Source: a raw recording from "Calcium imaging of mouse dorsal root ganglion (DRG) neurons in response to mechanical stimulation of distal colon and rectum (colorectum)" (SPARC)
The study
The authors image DRGs still connected to the colorectum ex vivo, stimulate the colorectum by distension, mucosal shear and then chemicals, and map where responding sensory neurons lie.

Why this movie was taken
It is one of many recordings collected to characterise colorectal afferents; not chosen for its content, so it may be uneventful. L6 DRG, female mouse, 16.7 weeks, saline group. VGLUT2 sensory neurons express GCaMP6f (brighter when calcium rises); widefield. Only a small share of a ganglion's neurons serve the colon. Stimulus, inferred from the file name: probably graded distension (steps from 15 to 60 mmHg); onset times not recorded. 'lyr2' may mean a focal layer (unsure). Top panel: fluorescence as deposited, reduced in size. Bottom: same field, aligned, each spot's rise over baseline relative to its surroundings (black none, white 5%), lightly smoothed in space and time; it hides whole-field changes, and focus shifts, movement or debris can light it up. Rings or crescents there when tissue shifts are probably dust. 175 frames, 0 to 34.8 s by the caption, one in 12 of 2100 kept, so brief events may be missed. The record's pixel size and frame rate don't fit this file; scale unknown.

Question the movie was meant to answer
Do any neurons in this ganglion change their calcium signal during the recording, and if so, which, when and for how long?

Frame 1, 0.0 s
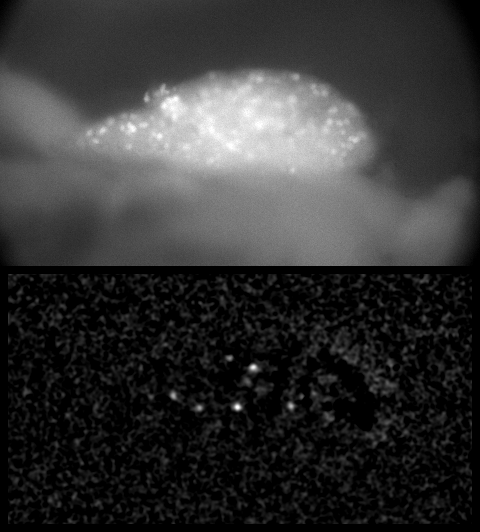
This L6 dorsal root ganglion holds the cell bodies of sensory neurons whose peripheral axons run, in part, to the colorectum and whose central axons enter the spinal cord. The bright dots crowding the dome-shaped ganglion are probably VGLUT2-lineage somata carrying GCaMP6f, with deeper cells blurring into the widefield glow; the dim bands around it are probably nerve or root and surrounding tissue. When the colon wall stretches, mechanosensitive endings depolarise and fire; spikes reaching the soma open voltage-gated calcium channels, and the calcium brightens GCaMP. Graded distension, the probable stimulus, should therefore pick out the few colonic afferents and hint at their thresholds.

Resting brightness says little about activity, since it also reflects expression level, depth and focus. But the ganglion may not be silent: about half a dozen compact, soma-sized spots, two of them strongest in mid-ganglion, already sit a few per cent above their baselines. Those neurons could be firing spontaneously, still clearing calcium from earlier activity, or already responding, because stimulus onset is unknown. A small tissue or focus offset could also contribute, especially to the diffuse patches near the ganglion's rounded end. Whether the spots decay separately, as calcium should, will help decide.

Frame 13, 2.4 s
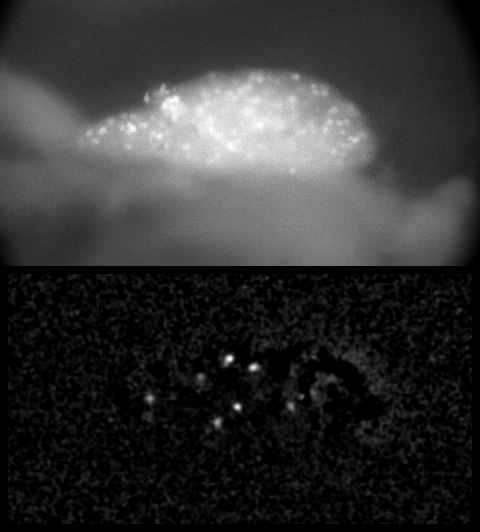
Individual neurons are now following separate calcium courses, which favours real activity over a focus offset, since movement should shift neighbours together. One mid-ganglion neuron, barely raised at first, climbs over about 1.5 s to rank among the brightest. A second, nearer the base, rises from about 0.4 s, a third toward the tapered end from about 1.2 s, and a fourth appears faintly only at the end. Meanwhile the two neurons closest to the tapered end at the start fade to background within about 2 s, while the two strongest cells stay raised.

The gradual climb probably reflects spike-driven calcium entry outpacing clearance. Fading suggests that firing stopped and pumps and buffers took over; the steady cells may be firing continuously or clearing slowly. The ganglion itself lies still throughout, so nothing yet marks a pull from the colon, and the staggered starts look more like unrelated spontaneous firing than a shared stimulus. The diffuse arc at the rounded end persists without resolving into somata; with the tissue at rest it is not a fresh shift, and probably just outlines a dimmer, quiet region.

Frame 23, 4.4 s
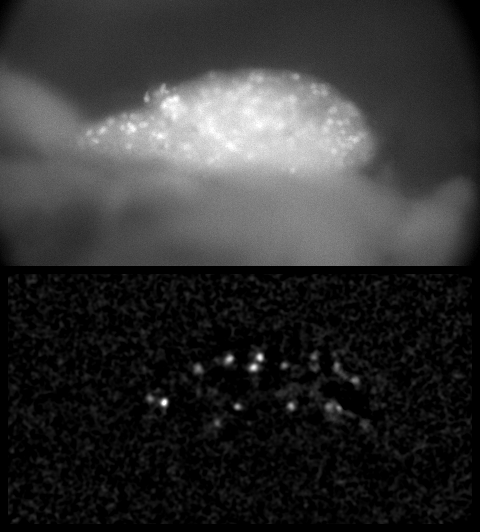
The ganglion has just been tugged, and its rounded half is starting to fill with calcium, so this is probably the onset of the first distension step. At about 4.2 s the whole ganglion jumps by a few per cent of a soma's width and stays there. By 4.4 s the rounded half has brightened by about 3%, several rim cells stand out and the diffuse arc has gone. The tapered half moves as far without brightening, and the brightening lags the jump, so spikes arriving from stretched endings explain it better than displacement alone; a tilt that refocuses the rounded end remains possible.

Toward the tapered end, where the surrounding tissue does not brighten, one neuron is barely visible at 4.0 s and the brightest by 4.4 s, in step with the tug: a good candidate for a distension-driven afferent. Before the tug, another mid-ganglion neuron had joined beside a cell already raised, appearing at 3.0 s and nearing its peak by 3.4 s while its neighbour stayed steady. That burst came too early to belong to the step and was probably spontaneous.

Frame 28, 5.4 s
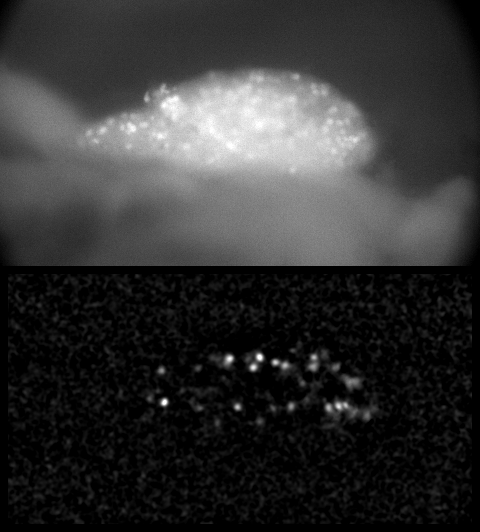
More neurons are joining while the ganglion lies still in its new position, so movement no longer explains the recruitment. The rounded half keeps brightening, to nearly 5% above rest by 5.4 s, as expected if many somata there, in focus and below it, are accumulating calcium during a sustained distension. Between the bright mid-ganglion pair and the rounded end, two adjacent cells climb together to about 8%. Low at the rounded end, a cluster resolves into about three distinct somata that also keep rising; the haze around them is probably out-of-focus neurons doing the same.

On the tapered-side shoulder a neuron emerges only from about 5.2 s, a second after the tug, which suggests slower recruitment or a slower build-up of calcium. The brightest tapered-end neuron holds near 11% for the full second, probably by continued firing, while its dimmer neighbour fades slightly. Individual cells thus take up the step at different speeds. The alternative, a lasting change of focus at the rounded end, would have appeared at once with the jump.

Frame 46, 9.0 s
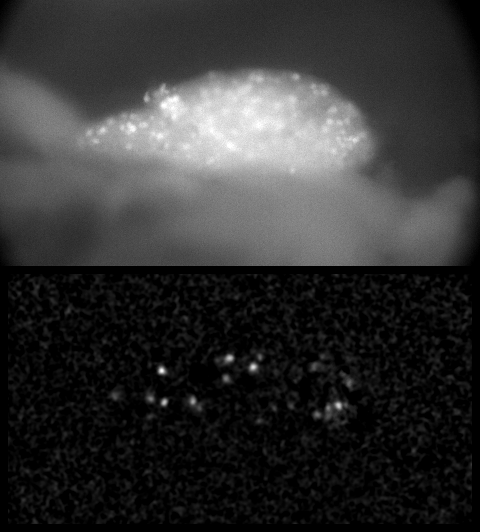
Under what is probably a held distension, the responding neurons adapt at different rates. The rounded half peaks near 5% at about 5.8 s and sags to about 3.6% by 8.6 s, although the ganglion has not moved, so firing is probably slowing while stretch persists. The two recruits beside the mid-ganglion pair fade most, whereas one cell of the low rounded-end cluster stays above 10%. The shoulder neuron climbs to near its peak by about 6.6 s and holds. The brightest tapered-end neuron stays high for about 4 s, then starts to dim.

Within the mid-ganglion pair, the cell that fired just before the tug fades while the other stays bright, so these two probably follow their own firing, not the stimulus. Two weaker cells, one mid-ganglion and one nearer the tapered end, emerge after about 7.8 s.

At about 8.8 s the ganglion slips back to its first position and the rounded end begins to dim. A hold of about 4.6 s matches the 5-s pressure steps used in comparable work on this preparation [PMC6513768], so this is probably the release.

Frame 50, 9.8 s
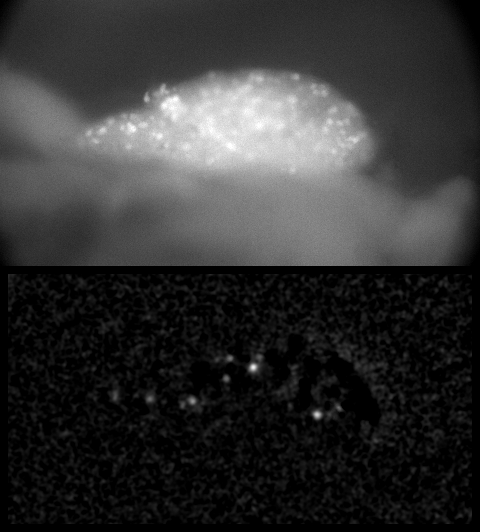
The responding neurons are clearing their calcium after the first distension has probably been released. The ganglion is already back in place at 8.8 s, but the rounded half takes about another second to fade, losing half its signal by about 9.4 s. That lag is what pumps and buffers, read through GCaMP6f, would produce; a pure shift would have dimmed everything at once. The shoulder neuron reaches background by about 9.6 s, and the brightest tapered-end cell, which began to ease just before the release, is nearly there by 9.8 s.

Other neurons ignore the release. The brightest mid-ganglion neuron holds its level, and a soma beside the low rounded-end cluster brightens steadily from about 8.6 s while the cluster fades, so it is firing on its own schedule or responding to the end of stretch. The dark arc that reopens at the rim, with haze outside it, outlines the rounded end as it quietens.

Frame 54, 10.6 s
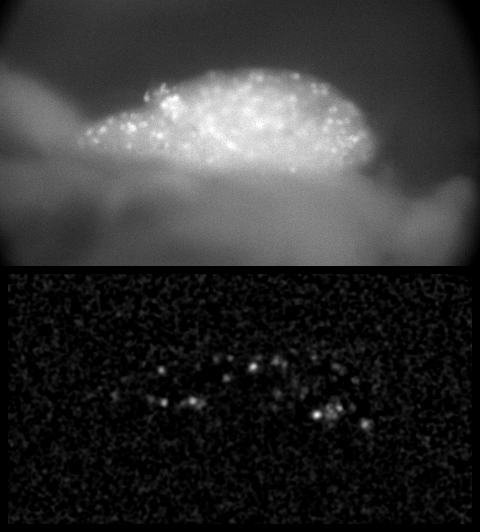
A second tug and a second wave of calcium begin together, probably the next distension step. The rounded end stays dark until about 10.4 s; then the ganglion jumps again in the same direction, about three times as far as before, and by 10.6 s the dark arc has largely cleared. The shoulder neuron and the bright tapered-end cell reappear, along with somata near the dome's top and in the low cluster. These are the same cells that lit after the first tug and faded after its release, so their repeat ties them to the stimulus. A shared onset is what a common stretch of the colon should produce.

Two neurons again stand apart. The soma beside the low cluster was already bright through the pause, and the brightest mid-ganglion neuron eases only slightly, so both are probably active independently of distension. A spot at the extreme rounded end appears by 10.0 s, before the tug, and strengthens afterwards; it could be either kind.

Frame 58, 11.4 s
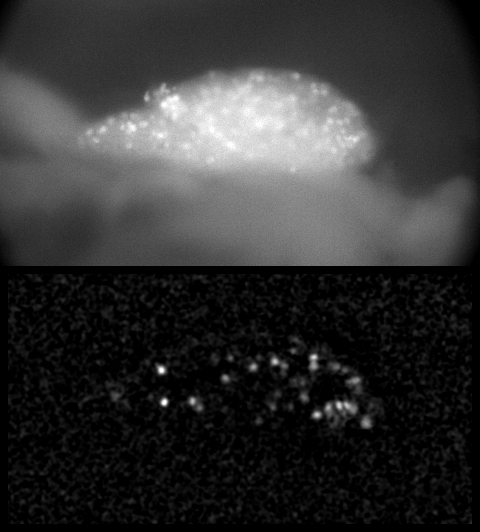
The second response reaches full size: the rounded half is again nearly 5% above rest, and cells along the dome's rounded side and rim brighten almost together. The ganglion has moved about three times as far as at the first tug, yet the brightening is no larger, so it does not scale with displacement. That favours calcium driven by colonic stretch, and suggests that the responding population was already close to its limit at the lower pressure. The low cluster now forms a row of closely packed, slanted somata, probably neighbours responding side by side.

The bright tapered-end neuron regains about 10% by 11.0 s, almost matching its first response, in tissue that moves but does not otherwise brighten. The shoulder neuron climbs more slowly. Meanwhile the brightest mid-ganglion neuron begins to dim and the soma beside the low cluster levels off, each on its own course, as expected if neither is driven by the step.

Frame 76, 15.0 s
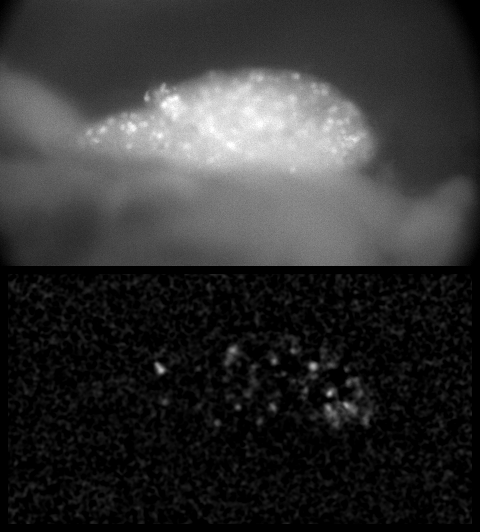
The second step is being held, and the neurons adapt at different rates in still tissue. The rounded half keeps most of its calcium, easing from about 5% to 4%, so much of that population probably fires throughout. The bright tapered-end neuron instead runs down from 10% to under 3% by 15.0 s, faster than in the first step: it may be rapidly adapting or fatigued by repetition. The shoulder signal stays raised near 6% and looks elongated, probably because two adjacent somata now contribute.

On the rounded side, one compact cell dips, then recovers from about 13.2 s, and another emerges from about 13.8 s to become bright by 15.0 s. Neither change coincides with a tug, so both probably reflect changes in firing. An elongated patch near the dome's top grows from 12.0 s, perhaps from another soma joining beside a fading one. The low cluster softens into haze after 13.2 s as one of its cells falls by half while a close neighbour barely changes, which movement could hardly do.

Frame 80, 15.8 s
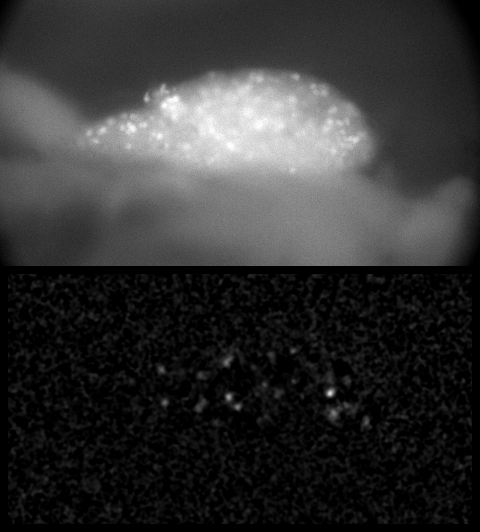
The second step has probably just been released, and the stimulus-driven neurons are clearing calcium while others carry on. The ganglion slips back at about 15.4 s, after a hold of nearly 5 s. The rounded half follows about 0.4 s behind, and the shoulder neuron and a rounded-side cell nearer the dome's top sink toward background by 15.8 s. Fading that trails the movement fits calcium removal after firing stops.

The neurons unconnected with the step now stand out. In mid-ganglion, one cell brightens from 15.0 to about 15.4 s and then eases, while its immediate neighbour emerges and overtakes it by 15.8 s; opposite changes in adjacent somata fit separate spike bursts. Toward the tapered end another soma begins a slow rise. On the rounded side, the compact cell next to the low cluster keeps most of its signal and becomes the brightest there, so it probably fires through the release or clears calcium slowly.

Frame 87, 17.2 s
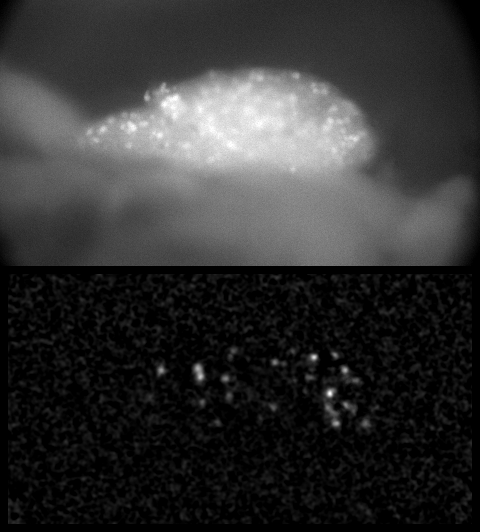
After a pause of about 1.5 s the ganglion is pulled a third time, farther than before, and the rounded end begins another shared calcium rise. The jump comes at about 17.0 s; by 17.2 s rim cells, the low cluster and the shoulder neuron are returning together, probably as the next, higher pressure stretches the colon. The dark zone recedes because these cells refill.

Several neurons keep their own timing. The mid-ganglion neuron that overtook its neighbour peaks at about 16.2 s and falls most of the way by 17.2 s, a brief burst followed by clearance. Between this pair and the shoulder, a two-lobed spot grows from about 16.0 s, before the tug; its lobes rise at different rates, so they are probably two adjacent active neurons. A cell near the dome's top also starts at 16.2 s, ahead of the pull, so the new step did not start it. The compact neuron beside the low cluster stays raised through the pause, then steps up with the pull.

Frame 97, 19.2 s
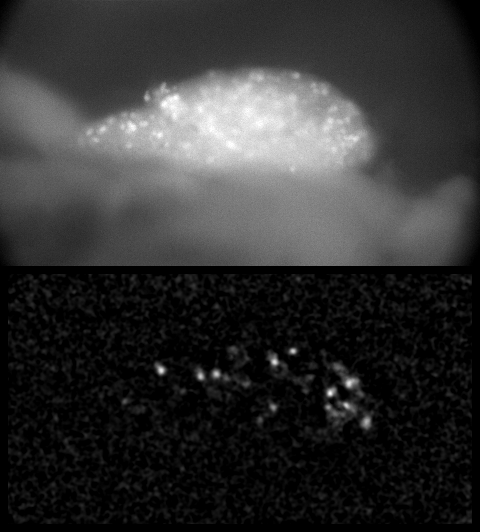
The third step is being held: the rounded half sits steadily near 4% above rest, while individual neurons trade activity on top of it. Near the dome's top, the cell that rose before the tug fades to background by about 18.2 s, although the stretch continues, whereas a neighbour toward mid-ganglion and a rim cell climb with the step and hold, as slowly adapting afferents would. The rounded-side cells merge into linked arcs without any further movement of the ganglion, so these arcs are probably crowded responding somata. The shoulder neuron climbs more gradually. The bright tapered-end neuron of the first two steps stays silent, so it no longer follows distension.

Farther toward the tapered end, a compact neuron flashes to 7-9% at about 18.4 s and is nearly gone by 19.2 s, a brief spike burst followed by clearance. The two-lobed spot loses its upper lobe while the lower persists, which favours two adjacent neurons. Beside it, a soma emerges at 18.8 s and is bright by 19.2 s; this burst matches no tug.

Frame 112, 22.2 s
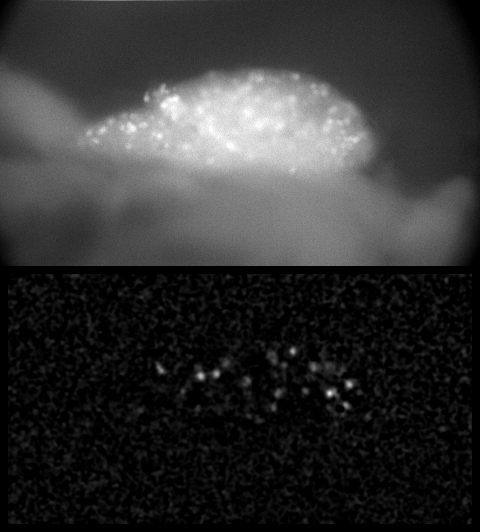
The rounded-side response builds through the held stretch and then collapses when the ganglion slips back, probably the release of the third step. From about 20.2 s somata on the rounded side and near the dome's top strengthen in turn, forming an arc, and weaker mid-ganglion cells follow; the tissue does not move, so this late growth probably reflects rising firing. The return begins at 21.8 s. The arc, the shoulder neuron and the low cluster then dim together, reaching about half by 22.4 s: one common stimulus has ended, and calcium is being pumped out of the neurons it drove.

Neurons that were not following the step are spared. The pair between mid-ganglion and shoulder stays compact and loses little, and the compact rounded-side neuron remains among the brightest, so it is active beyond the step. A small soma just below the pair peaks near 21.6 s and is almost gone by 22.2 s. It began to fall just before or with the release, so a brief independent burst remains possible.

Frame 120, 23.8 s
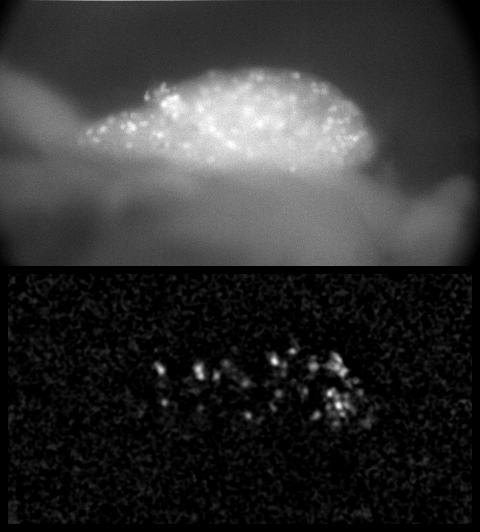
The ganglion is pulled for the fourth time, and the shared calcium response switches back on. Through the pause the shoulder neuron and dome-top cells fade and the rounded end goes dark; at 23.4 s the tissue jumps, and by 23.8 s these cells and the low cluster have refilled. The pulls at about 4.2, 10.5, 17.0 and 23.4 s are evenly spaced, lasting nearly 5 s with gaps of about 1.5 s, and the first three increase in size. That is what four computer-controlled pressure steps of 5 s should look like [PMC6513768], and it is hard to explain by bath flow or drift.

Some neurons hold calcium through both phases, including two mid-ganglion somata and the lower cell of the pair near the shoulder. Near the base, a soma is distinct by 22.8 s, before the tug, so it is probably spontaneous. The pair's upper cell began recovering before the tug and strengthens with it, on a different course from its neighbour, which fits two separate neurons.

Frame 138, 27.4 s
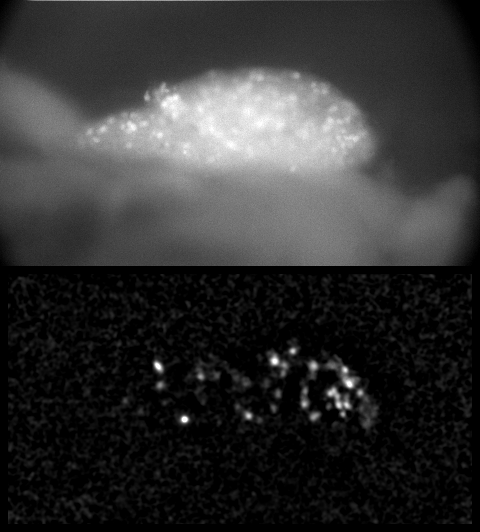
While the fourth step is held, with the rounded half again about 5% above rest, a neuron low on the tapered side, close to the base, makes the largest single rise of the recording. It starts at about 25.2 s, reaches half its height near 26.2 s and plateaus from about 27.2 s, some 18% above its earlier level in the unprocessed fluorescence. The tissue is not moving and no neighbour rises with it, so displacement is unlikely. Spikes probably opened calcium channels faster than pumps could respond. It began about 2 s after the pull and ignored the first three steps, so it could be a high-threshold afferent recruited late or a spontaneous discharge.

A cell just below the shoulder neuron makes a better-timed high-threshold candidate: silent before, it climbs within about 1.5 s of the pull and holds. The tapered-end neuron that answered the first two steps now gives only brief separate transients. The rounded-side somata stay lit in arcs, as in a sustained response; the two-lobed spot fades, mostly in its upper cell.

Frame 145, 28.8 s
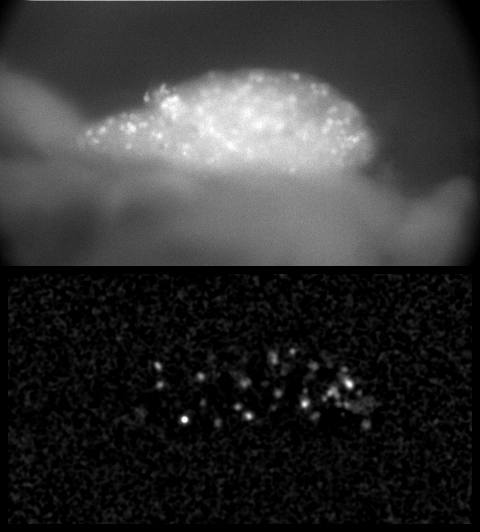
The fourth step is probably being released, which separates stimulus-driven neurons from the rest. The ganglion starts back at about 28.4 s. Only then do the rounded-side arc, the cells near the dome's top and the shoulder neuron weaken, each losing about half of its signal by 28.8-29 s. They held through the stretch, so this is a common end to firing followed by calcium clearance, as after the earlier releases.

The neuron low on the tapered side does not follow. It has held its plateau since about 27.2 s with no decay in the unprocessed fluorescence, so it is either still firing or clearing very slowly; distension is evidently not needed to sustain it. The compact rounded-side soma nearer mid-ganglion also stays high, near 9%, as does the soma toward the base, and the late-recruited cell below the shoulder keeps its smaller rise. In mid-ganglion, two weak somata become more distinct by about 28.0 s, before the release, and persist, so they are probably firing independently.

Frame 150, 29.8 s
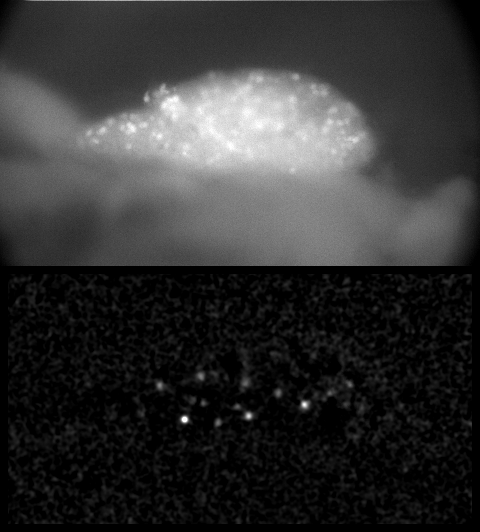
The distension-driven population is emptying of calcium, leaving a small set of neurons that fire independently or clear slowly. The ganglion is back at its resting position by about 29 s, yet the rounded half is still fading, from about 3.6% at 28.8 s to 2% by 29.8 s. The shoulder neuron is lost by about 29.2 s and the dome-top and rounded-side cells follow, so the dark zone spreads as they quieten. Many neurons stopping together is expected when one stimulus ends.

The neuron low on the tapered side has now held for about 2.5 s at its plateau. The mid-ganglion soma toward the base and a compact soma just inside the rounded side also barely change, the last in the very region where its neighbours fade; local movement or focus could not spare it alone. The cell below the shoulder, which rose only with the fourth pull, has not yet begun to fall, so it is either after-discharging or slow to clear. Fainter mid-ganglion cells persist with modest dimming.

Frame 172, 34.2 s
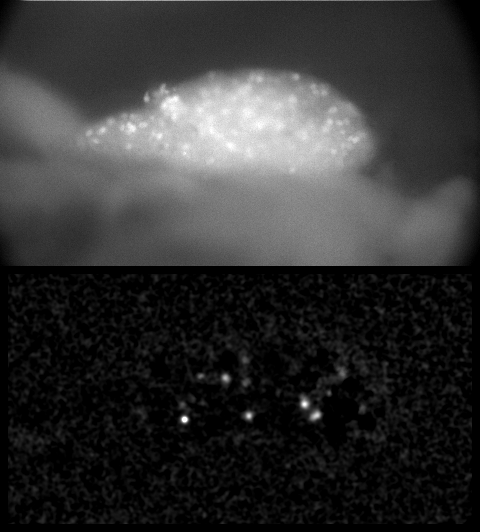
No fifth pull comes: the ganglion rests in its original position and the step-driven cells, the shoulder neuron among them, stay quiet. With the tissue still, the remaining changes are more likely to be calcium. The neuron low on the tapered side has now held its plateau for about 7 s without decay, more like continued firing than one burst. It is narrower than most responding somata, so a settled particle deserves a thought; but in another recording at this focal layer the same site starts bright and fades gradually over about 10 s, as a cell would.

The mid-ganglion soma toward the base also holds. The late-recruited cell below the shoulder finally fades by about 32 s. Beside the compact rounded-side soma, the neuron that was active around the second step lights again by 30.6 s and strengthens by 32.0 s. A mid-ganglion cell climbs from about 30-31 s and is clear by 34.2 s. Rim spots rise to 5-6% and fall over one to two seconds, so they are probably brief spontaneous transients.

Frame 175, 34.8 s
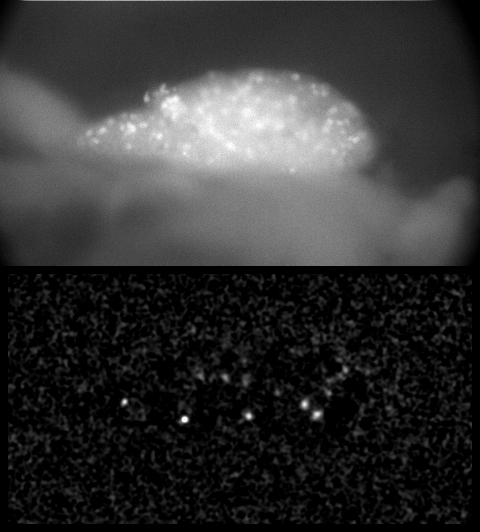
A neuron among the bright cells toward the tapered end is starting another calcium rise just as the recording ends. It is absent at 34.2 s, faint at 34.6 s and about 6% up by 34.8 s, with no neighbour rising beside it and the ganglion at rest. It is the cell that flashed near 18.4 s, and it gave smaller transients at other times, so a fresh spontaneous burst is likely, although no later frame shows its decay. The mid-ganglion cell that had become clear by 34.2 s weakens slightly.

The neuron low on the tapered side, now raised for about 8 s, the mid-ganglion soma toward the base and the rounded-side pair all hold. Across the recording, two kinds of activity separate. Many somata, mostly in the rounded half, with the shoulder and one tapered-side cell, filled and emptied with pulls on the ganglion that are probably the distension steps. Others, spread through the ganglion, fired or held calcium on their own schedules, including the low tapered-side neuron, whose link to the last step is unproven.

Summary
Colonic afferents carry wall stretch to the cord as spikes. Spikes reaching the soma open calcium channels, GCaMP brightens, and pumps and buffers then clear the calcium. This ganglion appears to do so four times together. At about 4.2, 10.5, 17.0 and 23.4 s it is pulled slightly within a frame or two, held for nearly 5 s and let go, with pauses of about 1.5 s. That matches the four 5-s pressure steps of comparable work [PMC6513768], so the pulls are probably the distension steps. During each hold the rounded half brightens by about 4-5%, and compact somata within it by more; after each release it fades over about a second.

Other neurons keep their own time: several were raised from 0 s, one mid-ganglion cell stayed bright for about 10 s, others gave short bursts, and one low on the tapered side switched on at about 25-27 s and stayed on.

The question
Yes, many neurons very probably change their calcium. About fifteen spots follow at least three of the four holds, mostly in the rounded half and near the dome's top, plus the shoulder cells. A tapered-side cell answers steps one and two (about 11 and 10%, running down during the second), misses the third and gives brief transients in the fourth; a cell below the shoulder rises only in the fourth. Movement alone fits poorly: the tapered half moves as far without brightening, the signal lags each pull and release, it does not grow as the pull grows about fivefold, and neighbours adapt differently. A tilt or focus change could still add to the diffuse part. Stimulus times were not recorded, so the link rests on the pulls. The low tapered-side neuron (about 18%, from 25.2 s to the end) is clearly real calcium or nearly so, but not clearly distension-driven. The 5% display ceiling hides peaks.

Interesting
1. The rounded half responds about as strongly to the first pull as to the fourth. If the pulls are rising pressures, most of these cells are low-threshold, with few recruited only at noxious pressure. In L6, high-threshold colorectal afferents cluster caudally and the other classes are spread out [PMC6513768]; which end is caudal here is unknown. Confidence is moderate that the response is neural, low on thresholds. Pressure recordings, reordered steps and nerve block with lidocaine would test it.

2. Responders differ in time course under the same stretch: some hold, some adapt within seconds, one tapered-side cell fails after two steps, and some build slowly. This could reflect rapidly and slowly adapting endings, or fatigue. Confidence is moderate. Longer steps with full-rate, unclipped traces would separate these.

3. Many active neurons ignore the steps, and adjacent mid-ganglion somata rise and fall in opposite directions (15.0-17.2 s). Spontaneous firing therefore seems common, with little spread between neighbours; colonic inflammation increases gap-junction coupling among satellite glia [PMC4602093], which could alter this. Confidence is low to moderate. Recordings without distension, with and without a gap-junction blocker, would help.

